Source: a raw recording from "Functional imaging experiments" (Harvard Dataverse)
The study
27 tethered Drosophila, single- or group-housed, were imaged by two-photon microscopy. Each expressed GCaMP6s and tdTomato in one mushroom body output neuron type (MBON03, MBON04 or MBON22) and had five 5-minute trials: alone, before, during, after-1h and after-2h.

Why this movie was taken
One recording of many, not picked for an event. This adult female was single-housed and never given a second fly (both inferred from the label "iso-alone"), so despite the file label "during" she is alone. It is epoch 3 of 5, about 14 min after epoch 1 began. She is head-fixed on an air-supported ball; walking is not shown and there is no timed stimulus. Three panels show one field of MBON04 neurites: top, GCaMP6s (green, calcium); middle, GCaMP6s dF/F, black (0 or less) to pale yellow (3 or more), F0 being each pixel's 20th percentile, with dim pixels damped; bottom, tdTomato (magenta, calcium-insensitive). Single plane, 0.311 µm/pixel, orientation unknown; 300 frames 1.00 s apart, each a mean of 8 raw frames, aligned on tdTomato and smoothed; exposed edges are filled by reflection. Focal drift, deformation and bleaching are uncorrected, so changes shared with tdTomato may not be calcium. The authors excluded the first minute because laser-scanning onset may affect fluorescence.

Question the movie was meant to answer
Does calcium in MBON04 neurites change over five minutes in a fly left alone, and if so where and when?

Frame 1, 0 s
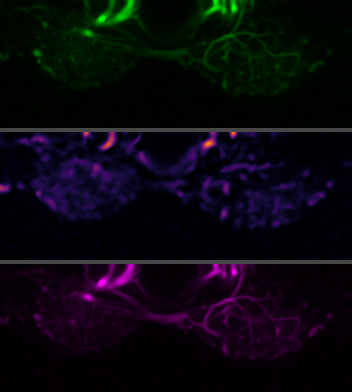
The neurites belong to MBON04, a mushroom body output neuron. In other work this type is a glutamatergic cell, one per hemisphere, with sparse dendrites in the β'2mp compartment and dense axons to both sides of the brain [PMC4273437]. There, Kenyon cells carrying sparse sensory codes excite its dendrites, dopamine adjusts those synapses, and activating it together with related glutamatergic output neurons drives avoidance and promotes wakefulness [PMC4273436]. Depolarization would admit calcium through voltage-gated channels, brightening GCaMP6s, while tdTomato reports how much neurite lies in the plane. With no second fly and no timed stimulus, the recording asks how much calcium varies with internal state or unseen walking.

Two arbors flank the midline, joined by a neurite bridge that probably carries signals between hemispheres. One arbor is fine and diffuse in this plane, while the other shows branching trunks; thick processes enter near both. Dendrites cannot be told from axon terminals here.

Calcium now reads modestly above its low baseline in both arbors, higher in parts of the thick processes and along a faint arc between them. Because F0 is a 20th percentile, mild positive values are expected and do not establish a response. The patchy pattern, strongest along neurite edges and bends, could equally reflect a slightly different focal plane, and laser onset may affect this first minute.

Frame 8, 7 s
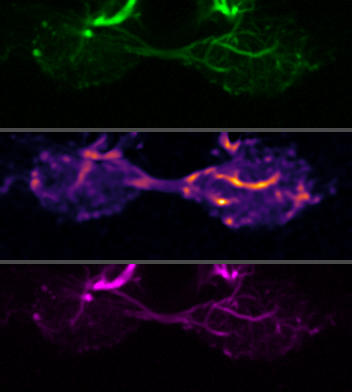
MBON04 calcium rises through both arbors and the bridge as scanning begins, and a brain movement then interrupts the view. From 0 to 3 s GCaMP6s brightens by about a quarter in both arbors while tdTomato stays level or dims; relative to tdTomato it climbs about 25% in the finer arbor and nearly 50% in the other. The arc between the thick processes gains almost nothing relative to tdTomato, so this is not a uniform change in the indicator. The arbors peak at about 2-3 s and the bridge nearer 5 s, perhaps because thicker neurites fill with calcium more slowly. The same fly's other recordings also open with such a rise, so laser onset probably drives it, whether by exciting the circuit or by some other effect on the indicator.

Between 6 and 7 s the brain shifts abruptly relative to the imaging plane. tdTomato redraws its anatomy along with GCaMP6s: a curved trunk now crosses the more branched arbor, and a new process descends into the finer one. Neurites do not rebuild within a second, so the intense dF/F along that trunk mostly marks newly sampled membrane. GCaMP6s relative to tdTomato is already declining by then, so the shift brings no added calcium. The fly probably moved, since body or proboscis muscles can tug the brain, though behaviour is not shown.

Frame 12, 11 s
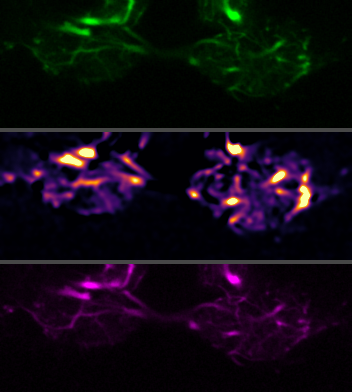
The brain moves again relative to the imaging plane, and this accounts for the strongest local changes, while the calcium raised in MBON04 at scan onset keeps easing. From 7 to 10 s the tissue appears to rock between two nearby depths: at 7 and 9 s the midline bridge reads higher and the trunks lower, while 8 and 10 s show the reverse, with matching changes in tdTomato, the bridge losing about a sixth of its signal in both channels from 7 to 8 s. Muscle or haemolymph pulsation could do this, though an acquisition cause is possible and 1 s sampling cannot give the true rhythm.

By 11 s a larger displacement brings a branching trunk into the finer arbor, reduces the opposite curved trunk to short segments, and nearly removes the bridge from the plane. tdTomato redraws the same anatomy, so the intense dF/F patches mark newly sampled neurite, and the bridge's fall to zero is not evidence of hyperpolarization. Across these moves GCaMP6s relative to tdTomato slips by about a tenth from 7 to 12 s in both arbors, as expected if calcium is decaying slowly from its early peak, although the change of neurite limits that comparison.

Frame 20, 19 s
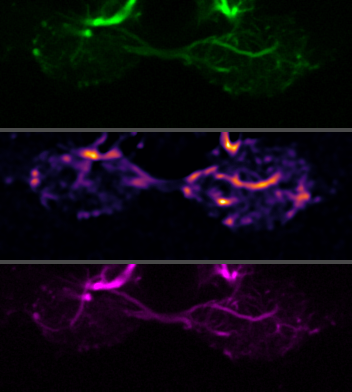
MBON04 calcium keeps falling from its scan-onset peak while the brain holds its displaced position for about five seconds and then swings back toward the depth seen around 7 s. During the hold, apart from a brief further shift at 15 s, the same branches stay in view and show no sudden calcium transient; GCaMP6s relative to tdTomato only drifts down by a few percent. A sustained posture or muscle contraction, followed by relaxation, could produce such a reversible displacement.

Between 16 and 19 s the midline bridge and the opposite arbor's curved trunk return in both GCaMP6s and tdTomato, so their dF/F gains mark re-entry into the plane, not depolarization.

The return makes a fairer comparison possible. Against the similar view at 7 s, GCaMP6s relative to tdTomato is lower by about 20% in the finer arbor and 15% in the other arbor and the bridge. The fading diffuse dF/F in the finer arbor therefore probably reflects falling calcium shared across the cell, not only different neurite. Its descending process is clear in tdTomato but weak in GCaMP6s.

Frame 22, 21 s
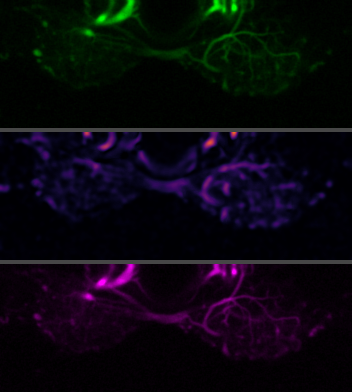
The brain completes its return swing by moving to yet another depth, so MBON04's dF/F drops without evidence that the neuron fell quiet. In the more branched arbor, the curved trunk of 19 s gives way by 21 s to a hooked trunk with fine side branches, and tdTomato redraws the same anatomy. Both trunks appear together at 20 s, probably because the move fell within that one-second average. The finer arbor's descending process leaves in tdTomato as well, which favours sampling over falling calcium there.

The hooked trunk is well filled with GCaMP6s yet reads only modestly above F0. Its pixels therefore probably contain this trunk for much of the recording, making this close to the brain's usual resting position. The faint arc above the bridge, noted at 0 s, has also returned, supporting a recoil after a transient movement. The bridge reads slightly higher at its centre, but tdTomato also thickens there, so depolarization is not established.

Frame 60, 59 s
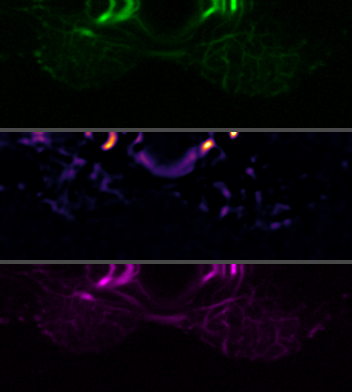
MBON04 calcium settles over these 40 seconds, while the brain keeps moving through a small set of depths that produce the largest dF/F changes. Between the closely matched views at 25 and 51 s, GCaMP6s falls by 11-17% through both arbors and the bridge, while tdTomato changes by 4% at most. The decline is steepest before 40 s and then flattens, as expected for recovery from the rise at scan onset. The arc holds constant relative to tdTomato, so bleaching of GCaMP6s everywhere is a weaker explanation, although bleaching could differ between neurites.

The hooked trunk stays in the more branched arbor at 27 s, weakens at 34 s and returns at 40 s. A curved trunk takes its place around 42-46 s and again toward 53-56 s. Twice, at 49 and 58 s, the brain swings for about a second to a further depth where the arc becomes a strong band across the midline in both channels; by 59 s fine branches fill the arbor as it recoils. tdTomato redraws each view. The arc and patches in the thick processes read high at both 34 and 59 s, when the anatomy is similar, so sampling depth explains them better than calcium bursts. Repeated brief muscle contraction could pull the brain this way, but behaviour is unseen.

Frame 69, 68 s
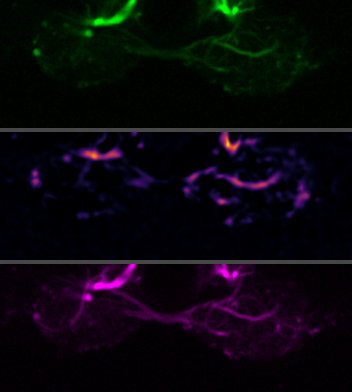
The brain holds nearly still from 60 to 64 s, then jumps between 64 and 65 s to a depth resembling the 19 s view. During the hold the same MBON04 branches keep almost constant GCaMP6s, so no large calcium transient occurs in them. After the jump, the curved trunk re-enters the more branched arbor in both channels, and the arc above the bridge vanishes. The trunk's dF/F climbs further to 68 s, but tdTomato also strengthens along it, so the tissue is probably still creeping into focus.

The finer arbor's descending process is again clear in tdTomato but weak in GCaMP6s, as at 19 s. That recurrence suggests persistently low calcium or uneven indicator signal there rather than a brief fall. The bridge is strong in tdTomato while its centre stays near zero dF/F. This is compatible with the easing suggested earlier, now beyond the laser-onset minute, but GCaMP6s bleaching or small depth differences could explain it too.

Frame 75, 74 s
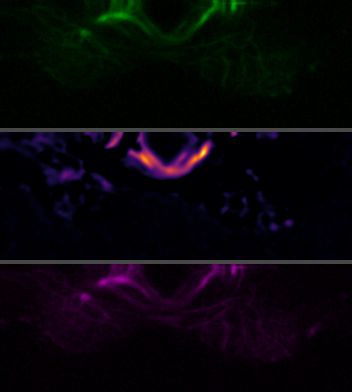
The brain lies still from 68 to 72 s, then swings in two steps to its furthest depth so far in this direction, and the dF/F map follows that motion. During the hold, MBON04's trunks and bridge keep nearly constant GCaMP6s, again arguing against a large transient in those neurites. At 73 s the hooked, looping trunk returns to the more branched arbor in both channels and dF/F falls almost to baseline everywhere. That supports this being the usual resting depth rather than a sudden silencing.

By 74 s the plane goes beyond the depths visited at 49 and 58 s: both arbors dim in both channels, and a V-shaped tract crosses the midline, joining the thick processes. This is the source of the faint arc seen earlier, and perhaps carries axons between hemispheres. tdTomato reveals the same tract, so its intense dF/F marks newly sampled neurite. The tract carries about twice as much GCaMP6s per tdTomato as the bridge, but that proportion is the same as in earlier views, so it gives no sign of calcium entering now. A strong body movement could cause such a shift, but behaviour is unseen.

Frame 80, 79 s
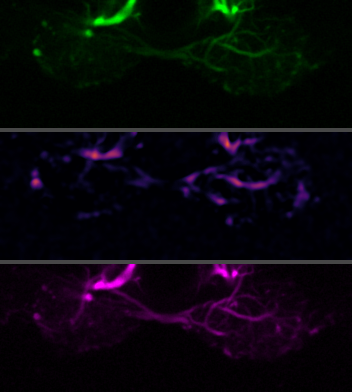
The brain swings back from its largest displacement in this direction in two fast steps, and MBON04's dF/F again follows the depth sampled. The V-shaped tract stays in view through 75 s. By 76 s it is only a faint arc, while the hooked trunk and bridge return in both channels. That view changes little through 78 s, with well-filled neurites but low dF/F, supporting a usual resting depth and giving no sign of a large calcium transient.

Between 78 and 79 s the plane moves to the level resembling 19 and 68 s. The curved trunk enters the more branched arbor in tdTomato too, so its dF/F gain mainly reflects sampling. The finer arbor's descending process is once more clear only in tdTomato, which now favours a stable difference in indicator signal or resting calcium over repeated falls.

A varicosity-like spot at the finer arbor's outer edge brightens by about 30% in both GCaMP6s and tdTomato as the plane moves. It carries more GCaMP6s per tdTomato than the surrounding arbor, but that proportion does not change, so the spot has come into focus rather than taken up calcium.

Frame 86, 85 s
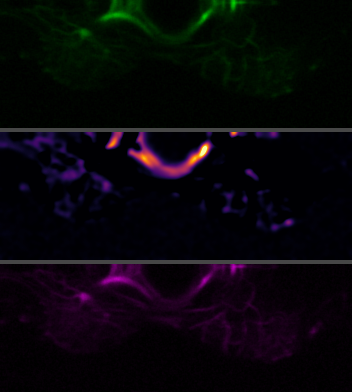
The brain holds still for about four seconds, then swings back to the extreme depth seen at 74 s, again carrying MBON04's dF/F with it. From 79 to 83 s the same trunks and bridge stay in view in both channels, with only small flicker in dF/F, so these neurites show no sustained or large calcium transient. The varicosity-like spot stays bright throughout the hold and disappears with the shift, as expected for a stable, depth-linked signal.

At 84 s faint traces of the midline tract join the fading trunk pattern, probably because the move began within that one-second average. By 85 s the tract crosses the midline and the bridge thins in both channels. The tract's midline part again looks stronger in GCaMP6s than in tdTomato, in the same proportion as at 74 s. This recurrence fits a lasting difference in indicator signal or resting calcium better than separate bursts. Repeated return to one extreme suggests a stereotyped body movement, though behaviour is unseen.

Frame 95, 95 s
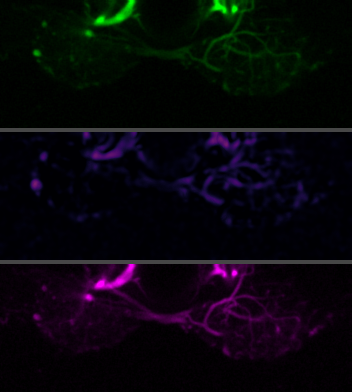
The brain recoils from its extreme position in stages, and MBON04's dF/F again follows the depth sampled rather than a calcium event. The midline tract loses most of its dF/F by 86 s, then persists as a faint arc through 92 s while bridge and branches stay visible in both channels. The arc weakens slightly at 90-91 s and recovers by 92 s in both channels, so even this small fluctuation looks mechanical. Partial muscle relaxation could hold the brain at such an intermediate depth, though the cause is unseen.

By 95 s the arc has gone and the looping trunk and bridge are prominent. Both gain modest dF/F, but tdTomato strengthens too, and GCaMP6s relative to tdTomato stays within a few percent through both arbors, so calcium remains low and steady. The varicosity-like spots at the finer arbor's outer edge return, again stronger in GCaMP6s than tdTomato. Their recurrence further favours locally high resting calcium or indicator signal over a new burst.

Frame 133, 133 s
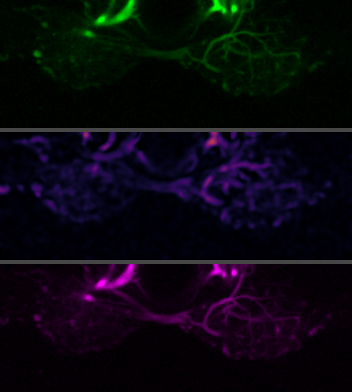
MBON04 goes through a real, shared calcium rise that begins near 119-120 s. Relative to tdTomato, GCaMP6s is flat until 118 s, then climbs by 133 s about 34% in the finer arbor, 28% in the other and 20% in the bridge. The arc stays level relative to tdTomato, and against the similar view at 95 s the finer arbor's GCaMP6s is about 30% brighter with unchanged tdTomato. A faint lift of background light around 128-134 s is far too small to account for this. A slow rise across both hemispheres fits depolarization spreading through MBON04, perhaps driven by Kenyon cell input, arousal or an unseen bout of movement. Because GCaMP6s recovers, irreversible bleaching cannot be the whole reason for the earlier decline.

Before this, the brain kept alternating between familiar depths, with the curved trunk in view around 98-101 and 110-114 s, and brief returns to the extreme midline-tract depth at 103 and 117 s. Calcium was steady through those swings: the tract's bright dF/F had the same balance of GCaMP6s and tdTomato as before. The rise starts within a few seconds of the last large swing and the brain moves less abruptly afterwards, which may point to a change in the fly's behaviour, though none is shown.

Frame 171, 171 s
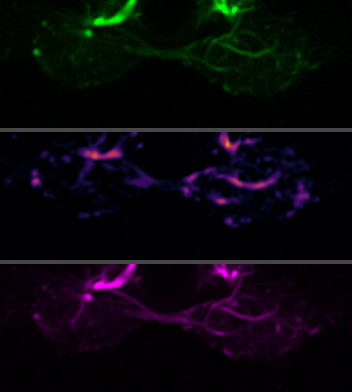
MBON04 undergoes shared calcium fluctuations while the brain moves only gently between nearby depths, before another shift takes over. Relative to tdTomato, GCaMP6s eases through both arbors and the bridge to a low near 146 s, loses most of the gain made by 133 s, then recovers fully by 158 s. Between 146 and 158 s GCaMP6s brightens by 26% in the finer arbor, 18% in the other and 12% in the bridge while tdTomato stays within 1%. Coordinated change across hemispheres fits slow variation in input or internal state better than isolated dendritic events, and the full recovery rules out bleaching as the cause of the dip. Background light outside the neurites rises around 128-134 and 153-163 s, but it amounts to only a few percent of the arbor signal.

By 171 s the brain has moved to the depth resembling 19 and 68 s. The curved trunk returns in both channels, so its intense dF/F mainly marks sampling. Calcium has partly eased by then, to about half the elevation seen at 158 s. The finer arbor's diffuse dF/F looks low for both reasons, and its descending process remains clearer in tdTomato, consistent with the earlier pattern at this depth.

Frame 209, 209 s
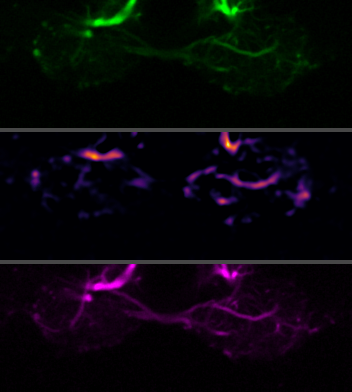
MBON04 goes through further shared calcium rises, then a clear decline, superimposed on gentler brain movement. Relative to tdTomato, GCaMP6s peaks near 180 s and again near 190 s, when both arbors stand 16-20% brighter than in the matching view at 177 s while tdTomato gains 5% or less. The tissue-free background is dark at 190 s, so added light is not the cause; a brief background flash at 185-186 s brings no matching peak. A bilateral change fits slow variation in synaptic input or internal state. By 196 s the finer arbor has eased while the opposite arbor and bridge remain raised relative to tdTomato, though a stronger arc shows that depth also differs there.

From about 200 s calcium falls in both arbors and the bridge, nearing its quiet level by 209 s. Between the matched views at 203 and 209 s, GCaMP6s drops 11-13% in the arbors against 2-4% in tdTomato. This could mean waning excitation or rising inhibition, which the movie cannot separate. The curved trunk returns in both channels at 184, 203 and 209 s, so its intense dF/F again marks sampling. The bridge's centre falls to zero dF/F with that view, while relative to tdTomato its signal declines gradually, so its zero is partly an effect of depth and does not show inhibition.

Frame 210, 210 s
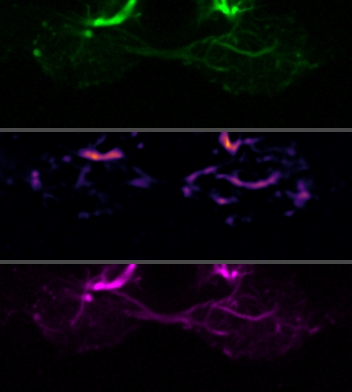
MBON04 shows no distinct calcium event over this second; the brain is probably creeping slightly in depth while its neurites stay at a low, steady calcium level. dF/F eases a little along the curved trunk, in the outer patch of the more branched arbor and in the finer arbor's scattered fragments. In tdTomato, the curved trunk also weakens slightly, while the loop branches beside the bridge and the branch descending from the nearby thick process become clearer. That exchange of neurites points to a small move toward the looping-branch view, so the mild dF/F loss need not mean less calcium entry.

The bridge's centre stays at zero dF/F although tdTomato still fills it. Its low signal therefore lasts beyond a single one-second average, but this does not separate low calcium from a depth or baseline effect, and active inhibition remains unsupported.

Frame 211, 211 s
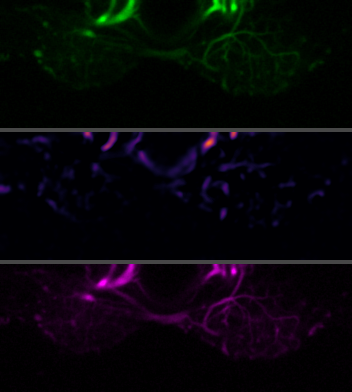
The brain swings abruptly back toward the intermediate depth last sampled around 120-127 s, and MBON04's dF/F is redistributed with it; no new calcium event is evident. In the more branched arbor, the curved trunk gives way within a second to the hooked trunk and its fine side branches, while the finer arbor's descending process drops out. tdTomato redraws both changes. The midline arc returns at low dF/F, with faint matching strands leaving the thick processes in tdTomato, so its gain marks re-entry into the plane. A sudden muscle contraction or relaxation could move the brain this fast, but behaviour is unseen.

The hooked trunk is well filled with GCaMP6s yet mostly near F0, again fitting a usual resting depth. The bridge's centre recovers faint dF/F as the plane leaves the curved-trunk depth. Its zero at 209-210 s was therefore largely set by depth and does not show inhibition. Relative to tdTomato, GCaMP6s reads about a tenth higher than at 210 s in the finer arbor and the bridge, but such a step with a change of depth cannot be taken as calcium entry.

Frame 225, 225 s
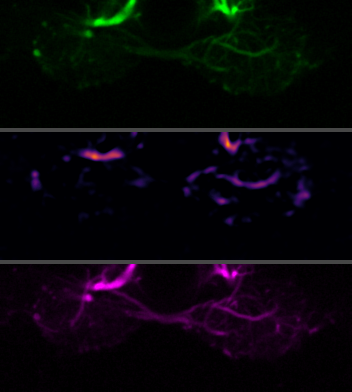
MBON04 calcium eases to its quiet level over these seconds, without a transient, while the brain makes one fast depth shift between 216 and 218 s and then holds. Up to 216 s the hooked trunk and bridge stay in view with only slight rocking. By 218 s the curved trunk replaces the hooked one in both channels, the midline arc disappears and the thick processes change outline, so their strong dF/F mainly marks sampling, as at 209 s. Against the closely matched curved-trunk view at 206 s, GCaMP6s at 225 s is 12-21% dimmer in both arbors and the bridge, with tdTomato within 4%. Less synaptic drive or a quieter internal state would do this.

During the hold to 225 s, dF/F brightens mildly around 223 s along the trunk and thick processes, then slips back. tdTomato's trunk also looks slightly crisper then and the balance of the two channels barely changes, so focus explains this better than a burst.

The finer arbor's descending process is again clear only in tdTomato, and its outer spot is strong in GCaMP6s, both fitting stable, depth-linked indicator differences. The bridge kept faint dF/F from 211 to 216 s, then lost it at its centre with the shift, again tying that zero to depth.

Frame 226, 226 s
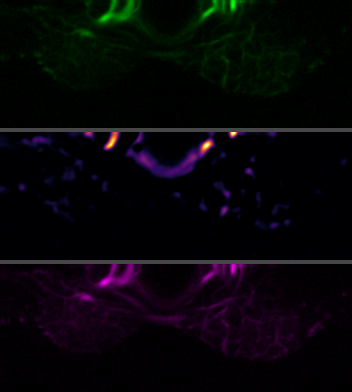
The brain jumps within a second from the depth it had held since 218 s to one resembling the arc-and-fine-branch view of 59 s, and MBON04's dF/F follows the newly sampled neurites. In the more branched arbor, a mesh of thin branches replaces the curved trunk; the finer arbor loses its descending process and bright outer spot, and the thick processes separate into parallel strands. tdTomato redraws all of this, so the very high dF/F patches on those strands probably mark membrane entering the plane, not calcium bursts. A sudden muscle pull could do this, though behaviour is unseen.

The midline arc returns as a continuous band, with its middle again clearer in GCaMP6s than in tdTomato. This fits the lasting difference in indicator signal or resting calcium suggested at 85 s. The bridge thins and dims in both channels, so its near-zero dF/F says nothing about inhibition. Both arbors show only weak, scattered dF/F, giving no sign of a large calcium rise shared across hemispheres.

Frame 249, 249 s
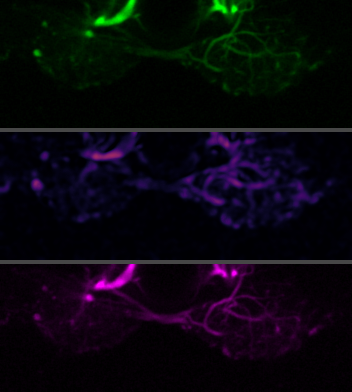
MBON04 calcium switches from its quiet level to a raised one within a few seconds. Relative to tdTomato, GCaMP6s is low from 228 to 241 s, then climbs about 25% in the finer arbor between 241 and 245 s, with the opposite arbor following by 247-249 s. Between the matched looping-trunk views at 232 and 249 s, both arbors brighten by about 40% while tdTomato gains 3-6% and the arc stays level. The bridge lags, gaining 18% in GCaMP6s by 249 s, perhaps because its thicker neurites fill more slowly. Kenyon cell input, arousal or a bout of movement could depolarize MBON04 on both sides this way, but the trigger is unseen. Background light outside the neurites steps up at about 244-245 s in both channels; it is too faint to create this rise, though it could mark the same unseen event.

Earlier, the brain cycled through familiar depths: the curved trunk entered at 234-237 s and the arc returned at 241 s, in tdTomato too, so those intense patches mark sampling.

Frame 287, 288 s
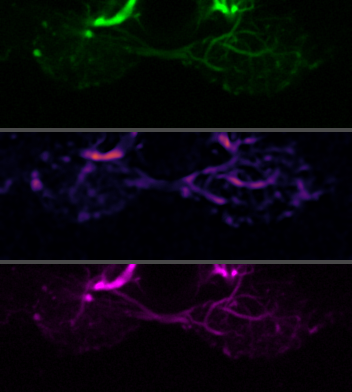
MBON04 calcium climbs to its highest level since the first seconds of scanning, in a series of slow peaks shared by both arbors and the bridge. Relative to tdTomato, GCaMP6s peaks near 264, 270 and 278 s. In the finer arbor it then stands about one and a half times the quiet level of 228-240 s, and in the other arbor and the bridge about 1.3 to 1.4 times. The bridge builds more smoothly, as a thicker neurite averaging the same events might. Between peaks the signal falls within a few seconds, for example by 285 s, and partly recovers by 288 s. Recurrent synaptic drive or repeated bouts of unseen movement could produce this rhythm; the arc rises only slightly, so a uniform optical change is unlikely.

The brain meanwhile alternates between the looping-trunk and curved-trunk depths. The curved trunk and thick-process edges read intensely at 255 and 274 s, when tdTomato also shows that trunk, so those patches mark sampling. Yet calcium is raised at 274 s too: against the similar view at 114 s, both arbors are 19-27% brighter in GCaMP6s while tdTomato is slightly dimmer. The bridge's centre nearly loses its dF/F at both times while its signal relative to tdTomato stays near its peak at 274 s, tying that loss to depth.

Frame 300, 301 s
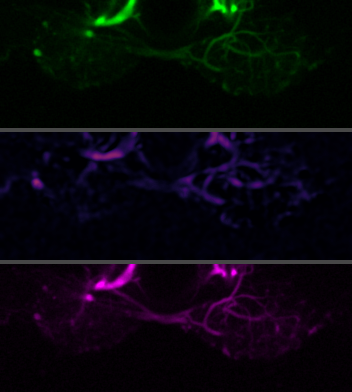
MBON04 calcium peaks once more near 291-292 s and then falls as the recording ends. The views at 292 and 301 s sample nearly the same neurites, with loop branches and part of the curved trunk together in tdTomato. GCaMP6s is about 20% dimmer across both arbors and 11% dimmer in the bridge by 301 s, while tdTomato loses only 3-5% and the arc does not change. Waning synaptic input or a change in internal state could produce this; the steep part of the fall comes within a few seconds, much too fast for bleaching.

The larger swings are mechanical: the loops replace the curved trunk at 294 s and the trunk returns at 297-299 s, in both channels. The bridge's centre again falls to zero dF/F only with that trunk and partly recovers by 301 s, supporting a depth effect over inhibition.

Across the five minutes, MBON04 calcium varies slowly and together in both arbors and the bridge, reaching about 1.4 to 1.5 times its quiet level. Depth shifts produce the brightest dF/F patches, which are not calcium events, and no transient confined to one branch is established.

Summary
MBON04 carries mushroom body output. In other work it is glutamatergic, with sparse dendrites in β'2mp and dense axons to both sides [PMC4273437]; activating it with related output neurons drives avoidance and wakefulness [PMC4273436]. Here its neurites form two arbors flanking the midline, joined by a bridge; a second tract or arc crosses beside it. GCaMP6s reports calcium and tdTomato the neurite sampled.

The brain repeatedly moved between a few depths, often within a second (6-7, 64-65, 73-74, 84-85, 210-211 and 225-226 s), with brief visits to a far midline-tract depth at 49, 58, 74, 85, 103, 117 and, less far, 226 s. Trunks, arc and thick processes entered or left in both channels, so the brightest dF/F patches were mechanical. Muscle contraction probably caused them, but behaviour is unseen.

Beneath this, calcium changed slowly and together in both arbors and the bridge. It rose within 2-5 s of scan onset and decayed over most of a minute, stayed low from about 60 to 118 s, rose from 120 s with a dip near 146 s and peaks near 158, 180 and 190 s, fell to its quiet level by 218-240 s, rose again from 242-249 s with peaks near 264, 270, 278 and 292 s, and was falling at 301 s.

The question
Yes. Relative to tdTomato, GCaMP6s in the arbors reached about 1.4-1.5 times its quiet level after the first minute. The clearest matched pair is 232 and 292 s: tdTomato differs by 3-5%, but GCaMP6s is 60% and 46% brighter in the two arbors and 36% in the bridge. The arc, as a built-in comparison, brightens 3%. Repeated recovery excludes steady bleaching, and the background light that rises at times is too faint to matter. The change is bilateral; the bridge tends to be slower and smaller, and the arc and thick processes change little. The opening rise appears in all five of this fly's recordings, so it probably belongs to laser onset. The later rises come at different times in most of them and have no known trigger. No transient confined to one branch is established, and brief events could be hidden by the depth shifts.

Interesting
1. Calcium was high when the brain was steadier. Abrupt shifts came about 19 times a minute during 60-118 s, 7 during 210-243 s, and 2 in the two raised periods. The fly's other recordings show the same tendency unevenly: clear in two, weak or absent in two. Different behaviours might set both, a low-confidence guess; filming proboscis, abdomen and legs during fast volumetric imaging would test it.

2. GCaMP6s and tdTomato differ consistently between neurites. Relative to tdTomato, the arc carries about twice the bridge's GCaMP6s and hardly fluctuates; the finer arbor's outer spot is strong and its descending process weak. The arc could be axon with little calcium entry, another labelled cell, or uneven indicator. The pattern is fairly secure, its cause is not. Single-cell labelling and calcium-free or saturating conditions would separate them.

3. The opening rise reaches the arbors in 2-3 s and the bridge in about 5 s but spares the arc. That favours a circuit response to scan onset over a uniform effect on the indicator, with moderate confidence. Imaging blind flies, or starting the scan with the eyes shielded, would test whether the flies see or feel the laser.

4. The arbors look unequal: one has clear trunks, the other is mostly diffuse. Oblique sectioning is the likeliest cause; true asymmetry between hemispheres is a low-confidence alternative. Full stacks with dendritic and presynaptic markers would decide.

